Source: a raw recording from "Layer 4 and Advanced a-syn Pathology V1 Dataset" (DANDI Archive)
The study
Alpha-synuclein preformed fibrils, which seed Lewy-like aggregates, were injected into mouse primary visual cortex (V1). Neuronal calcium was then imaged in vivo, in layer 4 at 3-6 months after injection and in another mouse line at a more advanced stage.

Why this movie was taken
It is one of many runs collected to follow V1 activity, spontaneous or during visual stimulation; it was not chosen for its content and may be uneventful. Live Scnn1a-Cre:GCaMP8s mouse 1270, 6 months after injection; the file does not say whether it received fibrils or was a control. The run is labelled DG, read as drifting gratings; stimulus times are not stored. Two-photon imaging of GCaMP8s, targeted mainly to layer 4 excitatory neurons: it brightens when they fire and does not label aggregates. Left: fluorescence. Right: dF/F of the same field against each pixel's 30th percentile in this clip, black 0% to white +100%; fine speckle is noise and embossed edges are tissue motion. Raw rate 10 Hz, 4 frames averaged, so 0.4 s per frame; 150 frames, 0-59.6 s, from raw frames 585-1184 of 1500. Frames were rigidly aligned and smoothed; contrast is fixed. Spatial scale is not recorded; the view may be rotated or mirrored.

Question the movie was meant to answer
Do labelled V1 cells change in fluorescence during the visual stimulation run, and if so, which cells, when, and how much in common?

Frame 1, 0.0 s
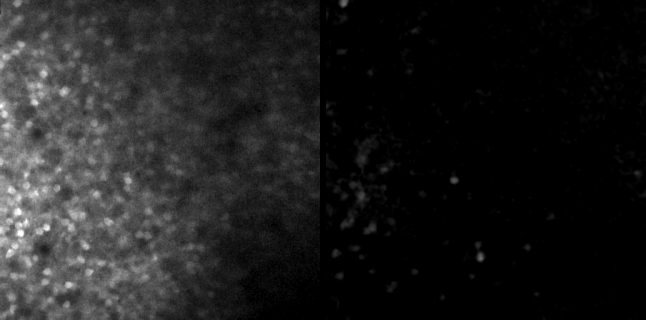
Layer 4 excitatory neurons of mouse V1 are the main cells here: small, densely packed cells that in V1 receive thalamic visual input, amplify it through local recurrent connections and pass it to layer 2/3. When such a cell spikes, calcium enters through voltage-gated channels and GCaMP8s brightens; extrusion and buffering then let it fade, so at 0.4 s per frame a short burst appears as a brief flash. Drifting gratings typically recruit subsets of V1 cells according to orientation and receptive-field position, so this run asks which cells respond and how far together. Alpha-synuclein aggregates could weaken synapses or alter excitability, but they are not labelled and this mouse's treatment is unknown.

At the start the network is mostly quiet with sparse activity. Labelled somata crowd one flank of the field and fade into dim haze across the rest, perhaps because expression or optical access is uneven; dark round gaps among them are probably vessels or unlabelled cells. Two well-separated, soma-sized spots stand clearly above baseline in dF/F, probably neurons that have just fired. Within the dense flank, a weaker, patchy rise spans several cells and the tissue between them, consistent with modest shared local activity including neuropil. One frame cannot tell whether a grating evoked it.

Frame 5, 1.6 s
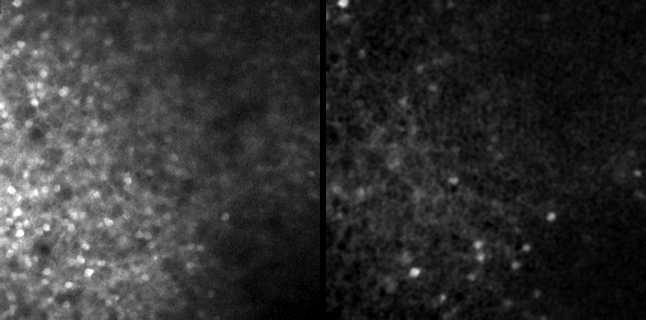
The layer 4 network moves from sparse firing into a broader active state, with strong responses still confined to a few cells. From about 0.8 s a weak rise spreads through the tissue between somata, while many small round gaps stay dark. By 1.6 s raw fluorescence is up by about a fifth on both the dense flank and the dim side, so the shared signal covers the whole field; it looks strongest among dense cells partly because dim tissue is damped in dF/F. This is probably summed calcium in dendrites, local axons and out-of-focus cells, as expected when shared input recruits the circuit. Stray light would add a constant and raise the dimmest tissue most, which is not seen, but a slight focus or excitation-level change could contribute.

Individual neurons join at different times: one at the field's edge, weakly active from the start, is strong by 1.2 s, one near the lower edge of the dense zone jumps at 1.2 s, and one at the dim margin climbs through 1.6 s. The early patchy flank activity largely fades, so the active set changes. The two initial spots persist, suggesting continued firing rather than one brief burst, and the lower is now clearly two neighbouring cells. A grating onset could explain this, as could arousal or spontaneous activity.

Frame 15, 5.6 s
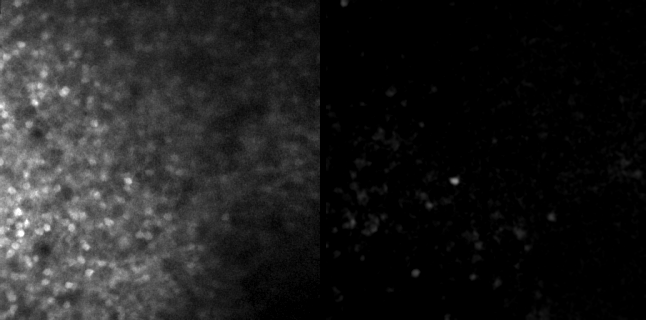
The layer 4 population peaks and then falls back to sparse activity. The shared signal between somata strengthens until 2.8 s, falls most steeply by 3.2 s and is gone by 4.0 s, so the shared state lasted only about three seconds. Fading input, together with local inhibition and adaptation, probably ended it.

Individual neurons leave on different schedules. A cell in the upper dense zone flashes around 2.4 s and is nearly lost by 3.6 s, while the lower-edge cell, dim-margin cell and neighbouring pair fade over several seconds. GCaMP8s normally decays faster, so some firing probably continued. One central cell instead jumps at 3.6 s, as the shared signal falls, and remains the strongest at 5.6 s. Its weaker earlier signal had a dark adjoining edge, so motion may have contributed. A focus change could add to the field-wide drop but not easily explain these opposite responses. A grating ending or changing direction would fit, as would a spontaneous state change.

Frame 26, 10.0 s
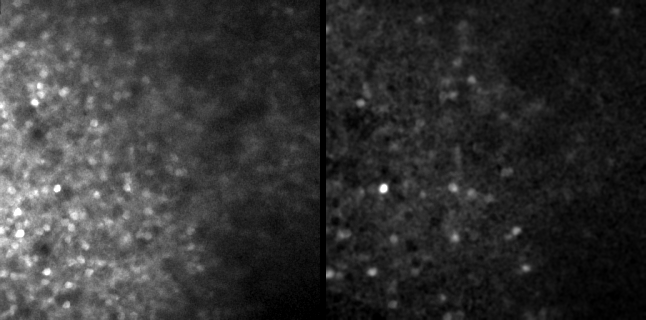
The layer 4 network passes through a brief shared rise, a quiet gap and then a slower second build-up, with largely different neurons leading each. At 6.0 s the signal between somata lifts, and by 6.4 s an upper dense-zone cell and the central cell's immediate neighbour brighten sharply. By 6.8 s the shared signal is gone, while these cells outlast it, the upper one longest. A brief synchronous volley could end this fast, since GCaMP8s signals can halve in about 0.2 s (in fly neurons, PMC10060165), though a small focus shift could contribute.

From 8.4 s a previously quiet dense-zone neuron jumps, and it stays among the strongest responders through 10.0 s, implying repeated spiking rather than one short burst. The background recovers more gradually, and several scattered cells, mostly lower in the field, join by 9.2 s. Shared drive probably raises the whole circuit while tuning or local connections select which cells fire strongly; a new grating direction would fit, but so would changing arousal. The central cell's signal has passed mainly to its neighbour, although motion may blur that pair.

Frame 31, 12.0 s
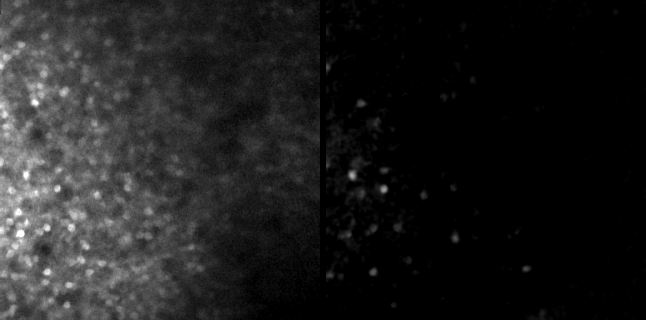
The active set in layer 4 turns over again, and a small local group in the dense flank takes over as the second shared build-up ends. The leading dense-zone neuron stays near the display maximum through 11.2 s, then fades but remains active at 12.0 s, so its firing has probably slowed. Near it, one neuron is rising at 11.2 s and is strong by 11.6 s, while two others also emerge, more weakly. Several cells farther toward the dim side meanwhile fade. Partial overlap between groups would fit neurons with different tuning or a shift in local recurrent activity.

The signal between somata ebbs by 10.4 s, recovers modestly in the dense flank by 11.2-11.6 s, then vanishes nearly everywhere within 0.4 s. Active cells survive but dim with it. GCaMP8s can lose half its signal in about 0.2 s (in fly neurons, PMC10060165), so an abrupt end of shared input could produce much of this fall. Yet raw fluorescence drops 12-14% on both the dense flank and the dim side, including where no cell had responded, so a focus or light-level change may also contribute. The cell-specific changes are the stronger evidence.

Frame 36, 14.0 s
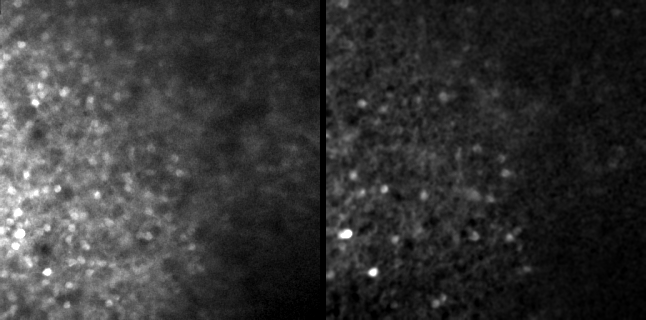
The layer 4 network goes quiet and then enters another shared active state, this time led by two sites in the lower dense flank. From 12.0 to 12.8 s the remaining active neurons mostly fade in place, as expected when firing slows and calcium is cleared; one dense-zone cell lasts best.

At 13.2 s the lower cell of the new pair of sites rises clearly, while the other only begins to rise. Both reach the display maximum by 13.6 s and hold it at 14.0 s, implying strong or repeated spiking. The second site is elongated, so it may be two adjoining neurons. The signal between somata builds over the same 0.8 s, and several weaker cells emerge toward the dim margin, while the previously strongest cell shows no comparable surge.

Shared input probably lifts the circuit while tuning or local recurrence selects these strong responders. A new grating or arousal could supply it; focus might contribute to the diffuse rise but hardly to such selective jumps.

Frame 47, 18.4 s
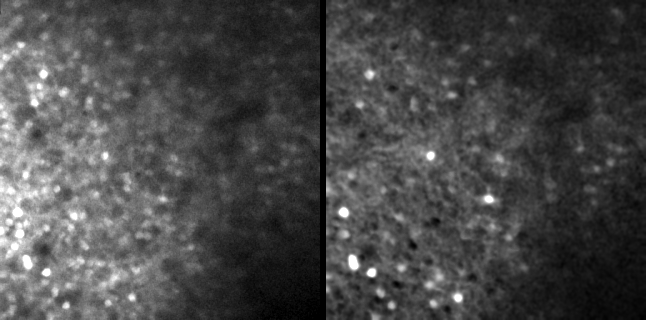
The layer 4 network hands activity to a new set of neurons, and here the selective firing clearly precedes the shared rise. The two leading sites of the previous state diverge. The elongated one weakens from 16.0 s and shrinks to a dim round soma, which supports two adjoining neurons. The lower cell dips at 15.6 s but recovers by 16.0 s, implying renewed spiking.

At 17.2 s, with the tissue between somata only slightly above baseline, a neuron and an elongated site in the lower dense flank are already intense, and a lower-edge cell and, by 17.6 s, a mid-field cell are rising. By 18.4 s these are brighter, a cell near the dim margin strengthens, one in the upper flank joins, and diffuse signal floods the field: raw fluorescence rises by more than a quarter in 0.8 s. Probably shared input reaches the best-tuned or most excitable cells first and then recruits the wider circuit, as a new grating could do. Arousal remains possible, and the brief shared rebound at 16.0-16.4 s, lost by 16.8 s, shows that focus may contribute to the diffuse part.

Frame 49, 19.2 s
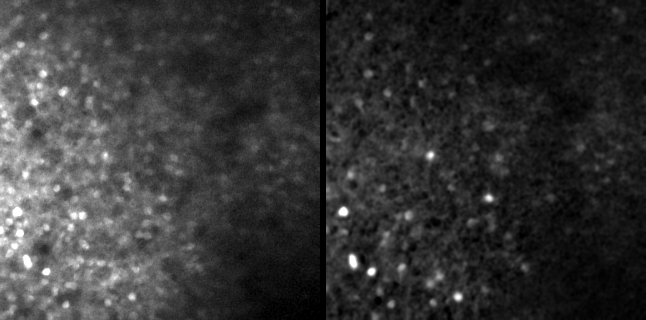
The layer 4 network loses about half of its shared activity while the neurons that led it keep firing, so the selective responses precede the shared one and do not fall with it. The signal between somata stays high through 18.8 s, then drops by about half over nearly the whole field by 19.2 s, although it is still well above baseline. The leading neuron and elongated site in the lower dense flank remain intense, implying continued spiking rather than slow decay from one burst. The mid-field, margin and lower-edge cells also survive but dim slightly, partly perhaps because they lose the haze around them.

Weaker recruits drop out sooner: the upper-flank cell fades from 18.8 s, and another upper dense-flank neuron peaks only at 18.8 s and is mostly gone by 19.2 s. One cell near the mid-flank becomes clearer only at 19.2 s, hinting at a late joiner.

Probably a brief common input weakened, or inhibition curbed it, while tuned or recurrently supported cells kept their drive. As at 12.0 s, the abrupt fall may include a focus or light-level shift; persistence of a grating cannot be confirmed.

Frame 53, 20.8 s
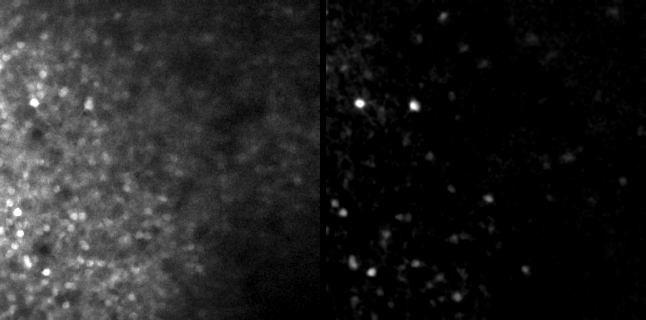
The layer 4 network hands its strongest firing from the lower dense flank to two neurons farther up, and this time the new leaders emerge as the shared signal is ending. One upper neuron jumps to the display maximum at 20.0 s; its neighbour follows at 20.4 s, and both remain intense at 20.8 s, implying strong or repeated spiking. A thin process runs from the first soma at 20.0-20.4 s and then dims, probably a dendrite in which back-propagating spikes opened calcium channels.

The former leaders, including the elongated site and the mid-field and lower-edge cells, fade in steps, as expected when firing slows. The signal between somata lingers, rises slightly at 20.0 s, weakens by 20.4 s and vanishes by 20.8 s. A focus or light shift may sharpen that last drop, but hardly explains the staggered onsets. Different tuning or local recurrence probably selects this pair; a new grating remains unconfirmed.

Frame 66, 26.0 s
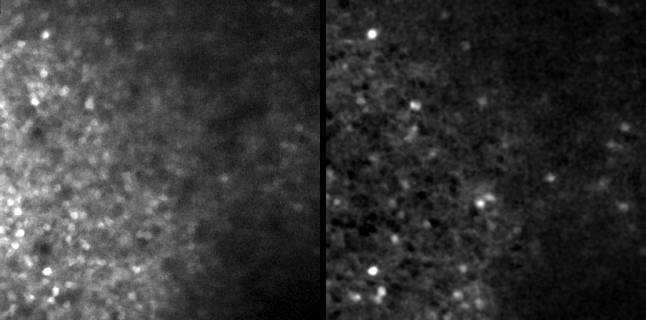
The layer 4 network goes quiet, makes one modest shared rise and then enters a stronger active state with a different leading set. By 21.6 s the signal between somata is lost and most cells are weak, but the second of the upper pair, the one that joined at 20.4 s, stays intense through 23.6 s, implying sustained spiking, while the first has dimmed by 21.2 s and persists at a lower level.

A neuron higher in the flank appears at 22.4 s, before the shared rise at 23.2 s. It outlasts the fall by 24.4 s and brightens again with the next build-up, probably from renewed firing. At 25.2 s a lower dense-flank neuron, only weakly active at 24.4 s, surges. Two adjoining mid-field neurons follow, strong by 26.0 s amid a local halo that may be their dendrites or out-of-focus neighbours. Several cells on the dim side join too.

Reuse of earlier participants in new combinations fits overlapping tuned or recurrent groups. Dark edges at 26.0 s suggest motion or focus contributes to the diffuse rise; a grating remains unconfirmed.

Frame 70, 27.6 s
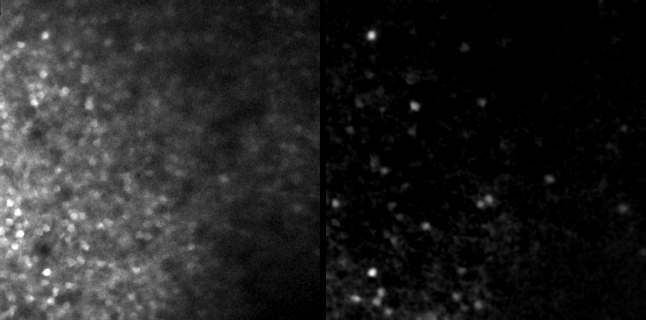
The layer 4 network passes the peak of its shared state and falls back to sparse firing carried by a few neurons. The signal between somata is strongest at 26.4 s, when fine threads show around an active upper mid-flank cell, the first of the earlier upper pair firing again; they are probably dendrites or axons of active neurons. The signal then loses more than half its strength within 0.4 s, and the rest is gone by 27.6 s. A steep fall with a short tail fits synchronous input ending and calcium being cleared, although focus may contribute.

The leaders outlast it: the high-flank and lower dense-flank neurons stay bright, implying continued spiking, while the mid-flank cell dims slowly. In the mid-field pair, the second cell catches up with the first at 26.4 s and is only marginally brighter as both fade, so adjoining neurons keep partly separate schedules. A few weak dense-flank cells become clearer as the haze lifts; at least one, distinct only by 27.6 s, may be a late joiner. A grating ending would fit, but so would a spontaneous state change.

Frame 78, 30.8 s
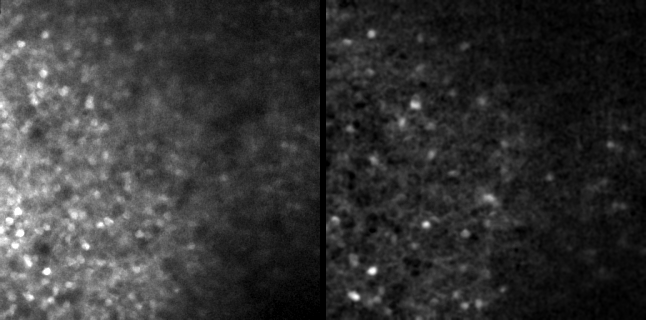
The layer 4 network keeps a small set of neurons firing while the signal between somata flickers around them, so sustained selective activity does not need a steady shared state. The diffuse signal is up at 28.0 s, nearly gone by 28.8 s, up at 29.2 s, collapsed by 29.6 s and up again by 30.4-30.8 s. Dark, soma-sized gaps at 29.2 s could be silent cells within active neuropil, but such fast reversals make small focus shifts or motion a likely contributor.

The lower dense-flank leader stays intense throughout, implying repeated spiking. A neuron above it climbs from 28.0 s to a peak at 29.2-29.6 s, then eases, while one nearer the edge strengthens and holds. The high-flank cell slowly declines, and two lower-edge cells peak near 28.8 s and fade.

Beside the persistent upper mid-flank neuron, a faint streak from 29.2 s condenses into a spot by 30.8 s, probably a newly active neighbour, perhaps with a dendrite. One of the mid-field pair also brightens again.

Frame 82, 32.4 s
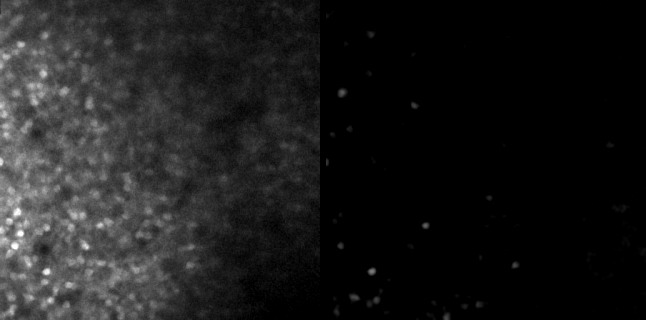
The layer 4 network winds down its previous active set while a few neurons join against the trend. The upper mid-flank cell dims stepwise from 30.8 s and its newly active neighbour fades within about a second, as do the mid-field pair and the cell near the lower flank edge; their firing has probably slowed, leaving calcium to clear. The lower dense-flank leader weakens but outlasts most of them. Meanwhile a neuron near the upper edge of the dense flank appears faintly at 31.2 s and is strong by 31.6-32.0 s, and two others, at the lower margin and lower edge, emerge by 32.0 s. These opposite, staggered changes imply selective drive, though its source remains unknown.

The signal between somata ebbs unevenly to 32.0 s, then disappears everywhere by 32.4 s. Raw fluorescence dims too, even where cells were inactive, so a light-level or small focus change probably adds to calcium decay. The surviving cells' simultaneous dimming therefore need not mean that they stopped firing.

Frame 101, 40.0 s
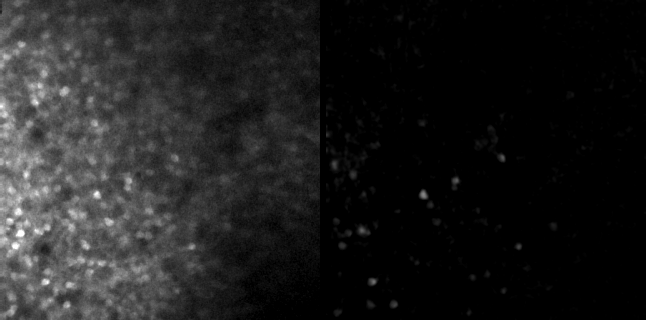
The layer 4 network goes quiet, then makes weak, broad rises, with firing shifting toward the middle of the field. The previous leaders, including the lower dense-flank neuron, keep fading through 33.6 s as their firing slows. At 34.4 s the signal between somata comes up across much of the field within one frame and lasts to about 35.6 s, yet individual cells rise only modestly, a lower dense-flank site being the clearest at 35.6 s. Weak, widespread input that brings few cells to strong firing could do this, but so could a light or focus change. A brief rise at 36.4 s and a longer one at 38.4-39.6 s follow.

Selective activity is clearer in a touching mid-field pair: one neuron leads from 35.6 to 36.8 s, and the other, silent then, draws level by 38.4 s, overtakes at 38.8 s and stays bright at 40.0 s after the shared signal has vanished, so it has probably kept spiking. Two more neurons toward the dim side stand out only then. Such handover between neighbours suggests that each receives its own mix of tuned or recurrent input. No grating can be tied to it.

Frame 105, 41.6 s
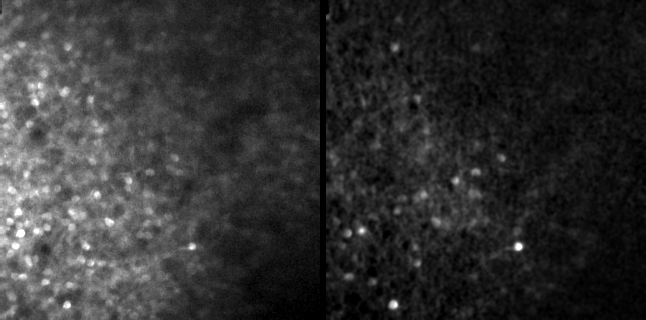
The layer 4 network enters a new shared state, led by a neuron at the dim margin that fires hard enough to reveal one of its processes. After a quiet 40.4 s, signal between somata appears across the field within one frame at 40.8 s, along with an upper-flank cell. It thins at 41.2 s and returns stronger at 41.6 s, especially mid-field; the abrupt start and flicker suggest that focus contributes.

The margin neuron instead climbs in every frame from 40.8 s to the display maximum, implying accumulating spikes. At 41.6 s a thin process runs from its soma toward the dense flank, probably a dendrite carrying back-propagating spikes, though an axon is possible. A lower dense-flank neuron is strong by 41.2 s and a lower-edge cell by 41.6 s, when another mid-field neuron also emerges.

The mid-field neuron brightest at 40.0 s meanwhile fades and a nearby one holds, so the new drive, perhaps a grating, is selective.

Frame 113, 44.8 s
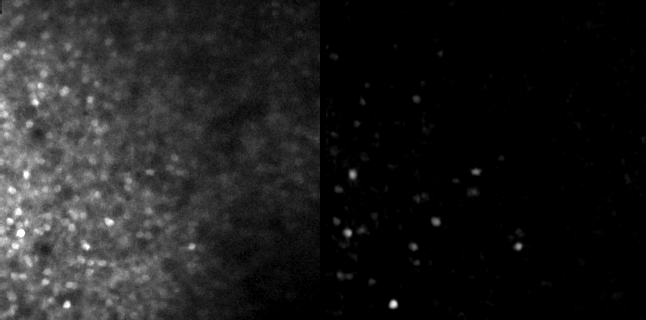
The layer 4 network peaks and then falls back to sparse firing, with neurons joining in sequence. A neuron in the lower mid-field, faint at 41.6 s, jumps by 42.0 s while the signal between somata is no higher. By 42.4 s it and another mid-field neuron reach the display maximum, an upper-flank cell is strong and diffuse signal peaks. A dense-flank neuron reaches full strength only at 43.2 s, as that signal wanes, and stays intense at 43.6 s. Such staggered recruitment suggests shared drive filtered by each cell's tuning, or activity passed on by local recurrence.

The margin neuron declines gradually; its process shows faintly again at 43.6-44.0 s and is lost by 44.4 s, probably as spiking slows, while the lower-edge cell remains strongest, implying continued firing. In an adjoining lower dense-flank pair, the lead passes from one cell to its neighbour between 43.2 and 44.0 s.

Diffuse signal ebbs until 43.6 s, then vanishes by 44.4 s, with survivors dimming together; a light or focus shift may add to calcium clearance. A grating remains unconfirmed.

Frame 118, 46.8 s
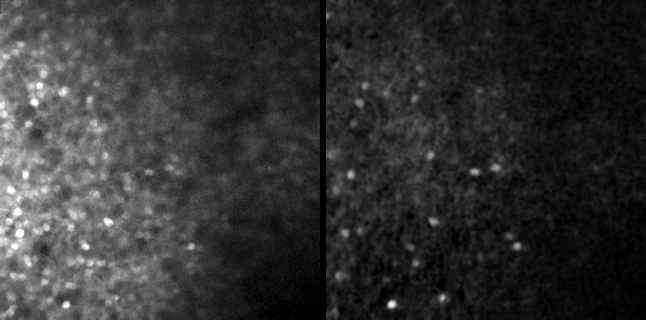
The layer 4 network goes from sparse, waning activity into a new shared state while a few earlier leaders persist. Until 45.2 s most active neurons dim as firing slows, although the lower-edge cell stays brightest. Small upper-flank neurons strengthen at 45.6 s, just before signal between somata spreads from 46.0 s, becoming strongest in the upper mid-flank by 46.8 s.

Selective recruitment follows: a mid-field neuron emerges at 46.4 s, its previously fading neighbour re-brightens by 46.8 s, a mid-flank neuron climbs over the same frames, and another lower-edge cell appears at 46.8 s. The dense-flank cell prominent at 44.8 s instead declines, so this is not uniform brightening.

The embossed texture from 45.6 s reflects a sideways offset of under one pixel, far less than a soma's width. It begins before the diffuse rise, and a similar offset at 37.2 s brought no rise, so it does not by itself show that the animal moved. Arousal remains possible: in other mice, locomotion raises V1 excitatory activity during visual stimulation but hardly in darkness (PMC5030095). A grating also remains possible.

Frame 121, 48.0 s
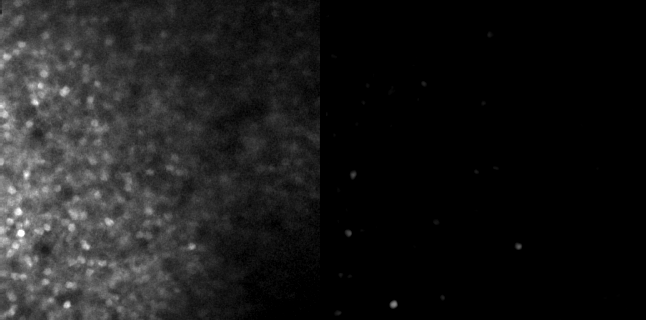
The layer 4 network drops out of its latest shared state, which lasted little more than a second, and returns to sparse firing. The signal between somata thins by 47.2 s, breaks into patches by 47.6 s and is gone by 48.0 s. The mid-field pair, the mid-flank neuron and the newer lower-edge cell dim step by step with it. Their short rise and prompt decay fit brief bursts followed by calcium clearance better than sustained firing.

The long-active lower-edge cell, the dim-margin neuron and two neurons in the dense flank outlast them, probably because they are still spiking. Against the trend, two small neurons above the mid-field become clearer at 47.6 s, and an upper-flank cell holds while its neighbours fade, hinting at weak late recruitment.

At 48.0 s even the survivors dim together and raw fluorescence falls by about 14% over the whole field, so a light or focus shift probably deepens this last step. A short grating response or a brief change in arousal would fit the state equally well.

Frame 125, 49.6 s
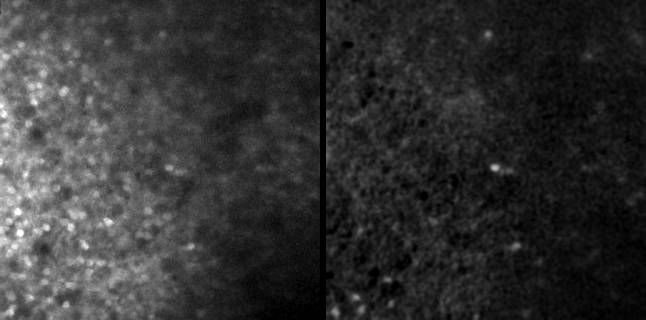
The layer 4 network recruits a mid-field neuron while its longest-running leaders wind down, again without a steady shared state. That neuron, barely visible at 48.0 s, jumps by 48.4 s, holds as the signal between somata thins at 48.8-49.2 s, and is strongest at 49.6 s, implying repeated spiking. A faint extension beside it may be a dendrite or an adjoining active neuron. A lower mid-flank neuron also rises by 48.8 s but is nearly lost by 49.6 s, more like a short burst.

The lower-edge leader fades in steps and the two dense-flank survivors weaken early, as slowing spiking would produce. Several neurons near the lower corner emerge from 48.8 s, so recruitment remains selective.

The diffuse rise at 49.6 s is harder to interpret: dense-flank somata look blurred and many soma-sized spots fall below baseline amid brighter surroundings. A focus shift probably contributes, and may exaggerate some cells' loss; a grating or renewed network drive cannot be separated from it.

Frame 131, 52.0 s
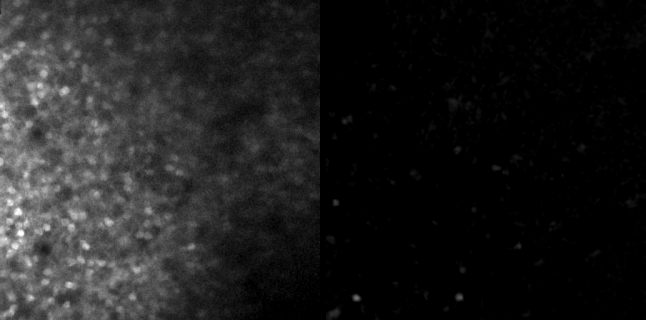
The layer 4 network drops back to sparse firing, with a few lower-edge neurons recruited as it does so. The signal between somata falls at 50.0 s, partly returns at 50.4 s and is nearly gone by 50.8 s; with such flicker, focus or light changes probably contribute.

The mid-field leader fades sharply by 50.0 s, so its spiking has probably slowed. The extension beside it now stands out as a separate spot, nearly as bright by 50.4 s, which favours an adjoining neuron over a dendrite.

Against this decline, a lower-corner neuron strengthens and another along the lower edge jumps at 50.4 s. Both stay brightest after the shared signal ends, then fade gradually to 52.0 s, consistent with a burst followed by slowing firing. A small dense-flank cell appears with them and persists weakly. An upper mid-field glow without a clear soma also lingers, probably an out-of-focus neuron or local neuropil. Selective late input could explain these responses, but no grating can be assigned.

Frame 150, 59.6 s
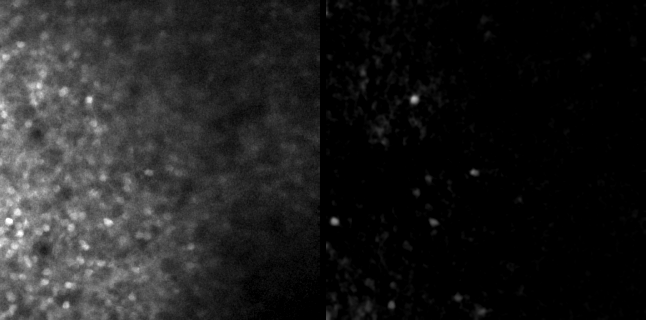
The layer 4 network goes quiet, then makes two more shared rises with different leading neurons. The lower-edge and lower-corner neurons fade by 53.2 s, but the corner cell is intense again at 54.0-54.4 s, so it has fired anew. An upper-flank neuron and a mid-field pair join it as signal floods the tissue between somata, leaving soma-sized gaps that may be silent cells, with some focus contribution. By 56.0 s these leaders have faded and others replace them; a dense-flank edge neuron and a margin neuron remain active in the quiet at 57.2 s.

The second rise, at 58.4 s, is diffuse with few strong cells. As it ebbs at 58.8 s, an upper-flank and a mid-field neuron that had fired together near 42.8 s jump together again, then fade as the haze clears by 59.2 s; the edge neuron persists.

Over the minute, then, small, shifting sets of cells fire on their own schedules over an intermittent shared signal, part of it perhaps optical. That shared signal recurs about every 4.0 s (near 6.4, 10.0, 14.4, 18.4, 26.4, 42.4, 54.4 and 58.4 s, with weak cycles between), as regularly timed gratings would produce, whereas individual cells show no such beat. With stimulus times missing this is an inference, and nothing here reports alpha-synuclein.

